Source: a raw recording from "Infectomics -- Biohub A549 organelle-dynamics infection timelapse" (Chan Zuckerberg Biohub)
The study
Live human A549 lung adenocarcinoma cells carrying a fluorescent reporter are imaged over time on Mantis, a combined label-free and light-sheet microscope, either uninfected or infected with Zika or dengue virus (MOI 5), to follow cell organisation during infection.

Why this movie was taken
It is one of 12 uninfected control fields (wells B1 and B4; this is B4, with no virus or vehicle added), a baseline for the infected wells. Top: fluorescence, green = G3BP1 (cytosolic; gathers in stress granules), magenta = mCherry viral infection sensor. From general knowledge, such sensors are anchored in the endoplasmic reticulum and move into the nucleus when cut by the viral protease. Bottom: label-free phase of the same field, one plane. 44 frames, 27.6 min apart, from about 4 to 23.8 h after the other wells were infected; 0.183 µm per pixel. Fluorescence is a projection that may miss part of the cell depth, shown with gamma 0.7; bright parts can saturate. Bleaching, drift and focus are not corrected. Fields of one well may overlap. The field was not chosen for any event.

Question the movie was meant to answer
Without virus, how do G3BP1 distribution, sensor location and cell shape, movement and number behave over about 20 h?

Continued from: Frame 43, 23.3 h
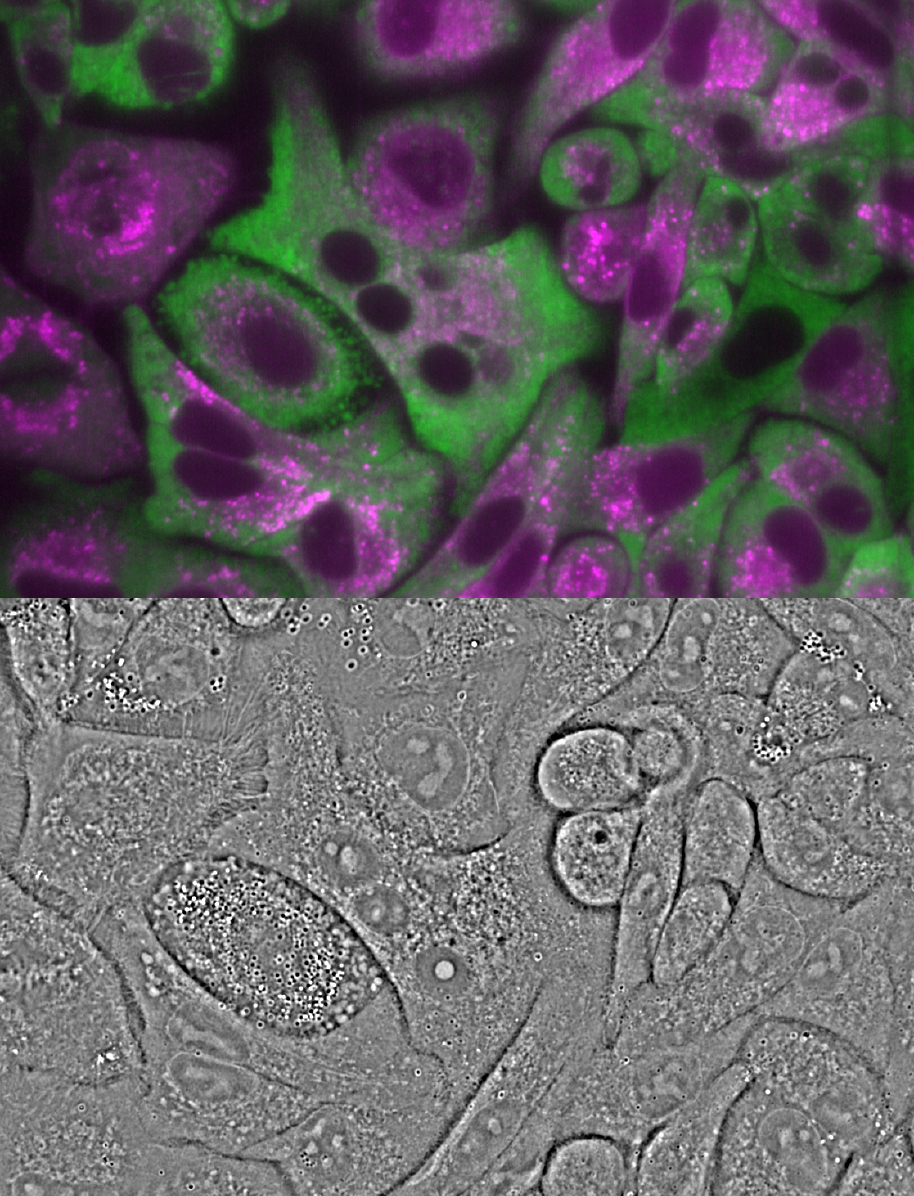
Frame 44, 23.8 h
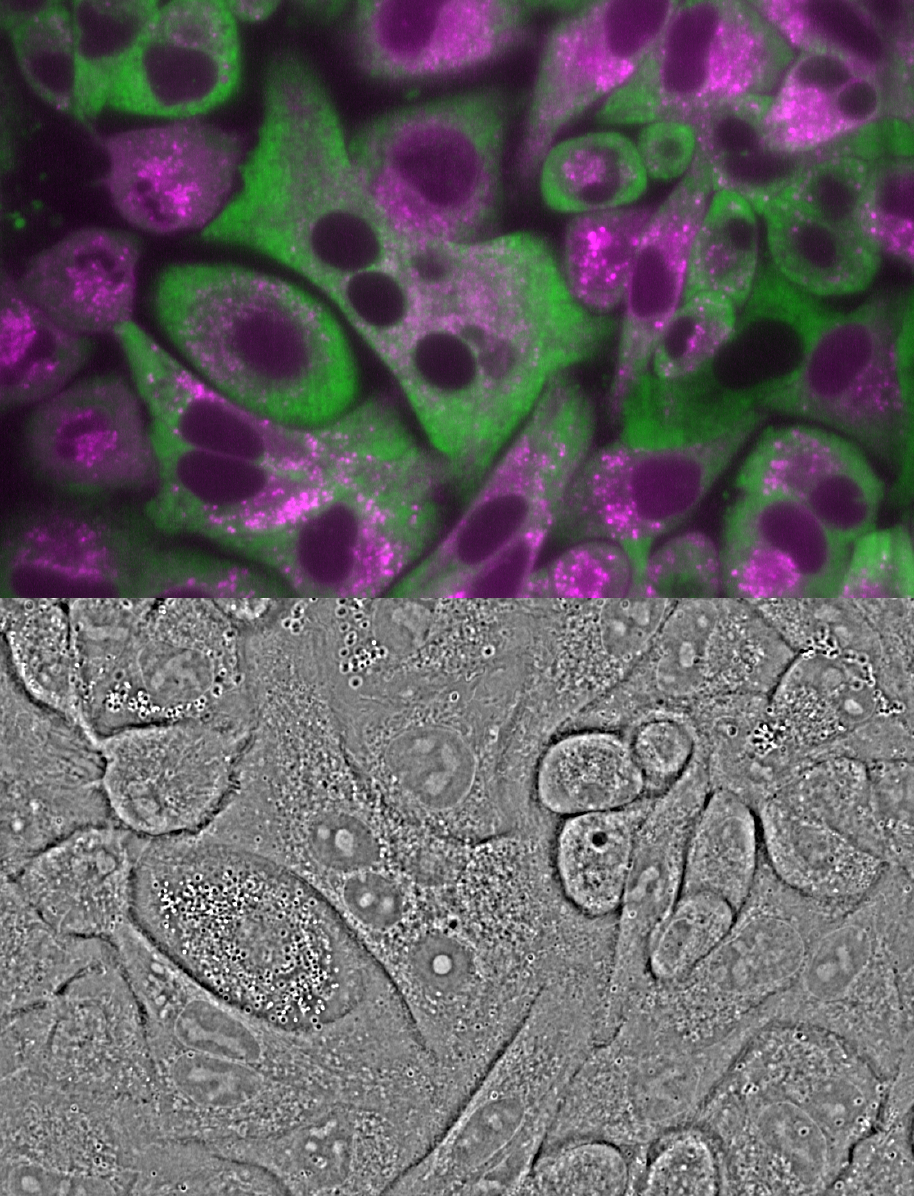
Both flat left-hand cells have completed mitosis, so the population is still dividing at the end of this uninfected baseline. The left-edge cell's suspected metaphase plate has given way to one daughter on each side, supporting that identification. The cell above has probably gone from nuclear envelope breakdown to two daughters in one interval. All four are compact and share out the sensor puncta, with irregular profiles poor in both reporters that are probably condensed chromatin or re-forming nuclei. Gaps open as they round.

The oval cell loses its G3BP1 knobs and extends a smooth, granule-free margin filled with diffuse G3BP1, as an actin-driven lamella would. This again favours reversible blebbing over stress granules. At the lower edge, an elongated cell rounds, perhaps entering mitosis. The small sphere above the compact cell now looks separate, and its previously uniform interior has a centre about 4 µm wide with roughly half the G3BP1 of its rim. A re-forming nucleus would look like this, which favours an unequal daughter, though a bleb with a vacuole is not excluded.

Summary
These uninfected A549 cells grow, divide and migrate, with G3BP1 dispersed in the cytosol as expected when translation is not broadly arrested. Most of the sensor stays in perinuclear puncta. From 4.0 to 23.8 h, I followed about eleven clear divisions and several probable ones, at 5.4–6.8, 9.1–10.4, 13.2–15.5, 19.2 and 23.3–23.8 h; these are too few to call synchronous waves. Cells typically pull in their edges, lose nuclear exclusion of G3BP1 as the envelope breaks down, split within one or two intervals, then respread and rebuild G3BP1-free nuclei. Sensor puncta are shared evenly in some divisions and skewed in others (9.5, 13.7 h). Between divisions, cells extend and retract, opening and closing gaps.

The multinucleate giant cell never divides. A vacuole appears over one of its five nuclei at 13.7 h, swells to about 10 µm by 16.4 h and is gone by 18.3 h, leaving four nuclei. The compact cell I first thought was dying survives and later spreads, and no cell visibly lyses.

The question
Partly answered. G3BP1 remains diffuse throughout (4.0, 13.7, 23.8 h), with no clear stress granules. The marginal dots in the oval cell (13.7 h) come and go with its edge. The sensor stays mainly perinuclear. A dim nuclear signal is present from 4.0 h, usually about 0.6 to 0.8 of the perinuclear level, and does not climb over the series. In a dengue-infected field of the same plate, nuclear signal starts similar but is typically several times the perinuclear level by 23–24 h. The presence of nuclear sensor therefore cannot indicate infection, but a nucleus much brighter than its surroundings can. Cell shape changes continuously through motility and mitosis (9.5, 15.5, 23.8 h), and divisions add cells.

Rates and net growth remain unmeasured because cells cross the field's edges. Granules lasting less than 27.6 min, or lying outside the captured depth, could be missed. One field cannot represent all controls.

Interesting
Nuclei carry diffuse sensor without virus, and division is not required: mother nuclei hold it before mitosis (8.1 h), and the undivided oval cell keeps it throughout. In the pair born at 9.5 h it is about 1.5-fold higher, so some free mCherry may enter around division. Clipped mCherry is another likely source: it can be released from fusions in lysosomes (PMC3931630), and a lysosomal route into nuclei was reported in HeLa cells (PMC13399571). Out-of-focus cytoplasm also contributes. An uncleavable sensor and a histone marker would separate these.

The oval cell repeatedly forms G3BP1 knobs at its edge that could be scored as stress granules. Blebs or retraction remnants are likely, because the knobs match lumps in phase and vanish on respreading. A membrane marker, TIA1 or poly(A) RNA staining, and an arsenite control would separate them.

The giant cell seems to lose a nucleus and live. The vacuole formed over a profile with a nucleolus (visible until 13.2 h), and no nucleus reappeared after its collapse. I am fairly sure the profile was a nucleus; whether it ruptured, was broken down or swelled into the vacuole itself is unknown. Its smallest nuclear profile also dims late (23.3–23.8 h), perhaps by rupture or a depth shift. LAMP1, dextran, lamin, DNA and nuclear-import reporters in z-stacks would distinguish these.

